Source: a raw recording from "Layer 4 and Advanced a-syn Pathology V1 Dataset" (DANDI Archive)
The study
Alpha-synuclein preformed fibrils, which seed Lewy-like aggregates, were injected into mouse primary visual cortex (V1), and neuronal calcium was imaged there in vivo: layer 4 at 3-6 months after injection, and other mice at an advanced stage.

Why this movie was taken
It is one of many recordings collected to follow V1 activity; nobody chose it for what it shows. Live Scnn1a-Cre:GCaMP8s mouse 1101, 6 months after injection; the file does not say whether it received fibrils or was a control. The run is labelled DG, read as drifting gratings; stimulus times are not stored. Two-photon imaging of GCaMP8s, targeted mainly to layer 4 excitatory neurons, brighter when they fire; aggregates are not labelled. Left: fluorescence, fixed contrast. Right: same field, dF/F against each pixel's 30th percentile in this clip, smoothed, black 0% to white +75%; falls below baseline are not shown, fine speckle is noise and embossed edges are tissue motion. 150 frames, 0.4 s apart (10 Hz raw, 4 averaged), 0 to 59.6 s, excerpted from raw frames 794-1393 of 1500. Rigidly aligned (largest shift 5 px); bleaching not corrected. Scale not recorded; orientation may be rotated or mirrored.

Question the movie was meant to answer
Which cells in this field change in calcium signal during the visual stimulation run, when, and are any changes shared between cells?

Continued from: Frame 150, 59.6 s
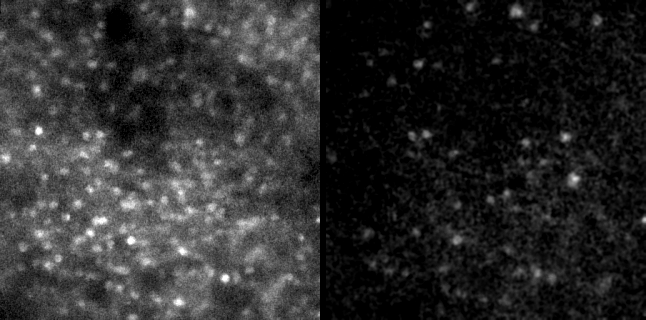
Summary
Layer 4 excitatory neurons receive visual input through the thalamus and excite one another; GCaMP8s brightens as spiking brings calcium into them. Here activity stayed sparse and kept passing between small sets of neurons. A few cells rose within 0.8-1.2 s, another set took over by 4.4 s, and two neurons carried strong activity at 10.0 s before fading. About a dozen neurons rose together at 16.8 s. A crowded-region neuron then became one of the strongest responders, stayed strong to 23.6 s and was faint by 26.8 s. Activity was thinnest around 30-33 s. A dim-zone border neuron and a crowded-region neuron overlapped near 37-39 s; both faded around 41.6 s and later returned, the second at 42.8 s and the first at 49.6 s. Touching neurons exchanged dominance at 44.8-47.6 s, and several lateral neurons started together at 52.0 s and led until 56.0 s. Seconds-long signals probably reflect repeated spiking; differing tuning, adaptation and recurrent excitation could drive the handovers. A field-wide glow came and went, often without matching somatic activity.

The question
Partly answered. Many separate neurons change: the pair persistent at 10.0 s, the lateral and border cells at 34.0 s, the touching crowded-region pair at 47.6 s, and margin and dim-zone-border cells at 59.6 s. Some changes are shared. Onsets cluster beyond chance at 1.2, 16.8, 21.2, 37.2, 41.6 and 52.0 s, less securely at 27.2 s, when tissue moved, and at 56.4 s; the glow may add to some of these. Most neurons then follow their own time courses. The field-wide rises are also shared. They scale with local fluorescence, so stray light is unlikely and neuropil activity is the best fit, but focus changes cannot be ruled out. Without stimulus times, visual responses cannot be told from spontaneous activity; without treatment, no change can be linked to alpha-synuclein.

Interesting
1. Touching crowded-region neurons exchanged dominance at 44.8-47.6 s, one brightening as the other dimmed. They could have different tuning, or one could adapt. I am fairly sure of the exchange, unsure of the cause; repeated trials with known grating directions, demixed traces and recordings at nearby depths would test it.

2. Some neurons stayed elevated for seconds, including one dim-zone border cell from 34.8 to 41.2 s, longer than GCaMP8s decay after a brief burst; it was strongly active again from 49.6 s. Sustained drive or recurrent support could explain this. I am confident of the duration, less of continuous spiking; timed gratings, grey-screen periods and simultaneous electrical recording would help.

3. The glow often rose or fell by 10-20% within 0.4 s, by a similar fraction in dim and crowded tissue, while somatic contrast changed only about half as much. Coherent neuropil input is the likely source, as reported in mouse V1 (PMC5519560), although small focus changes could contribute. My confidence is moderate; soma-targeted GCaMP8s, stimulus and pupil timing, and a second calcium-insensitive label would test it.

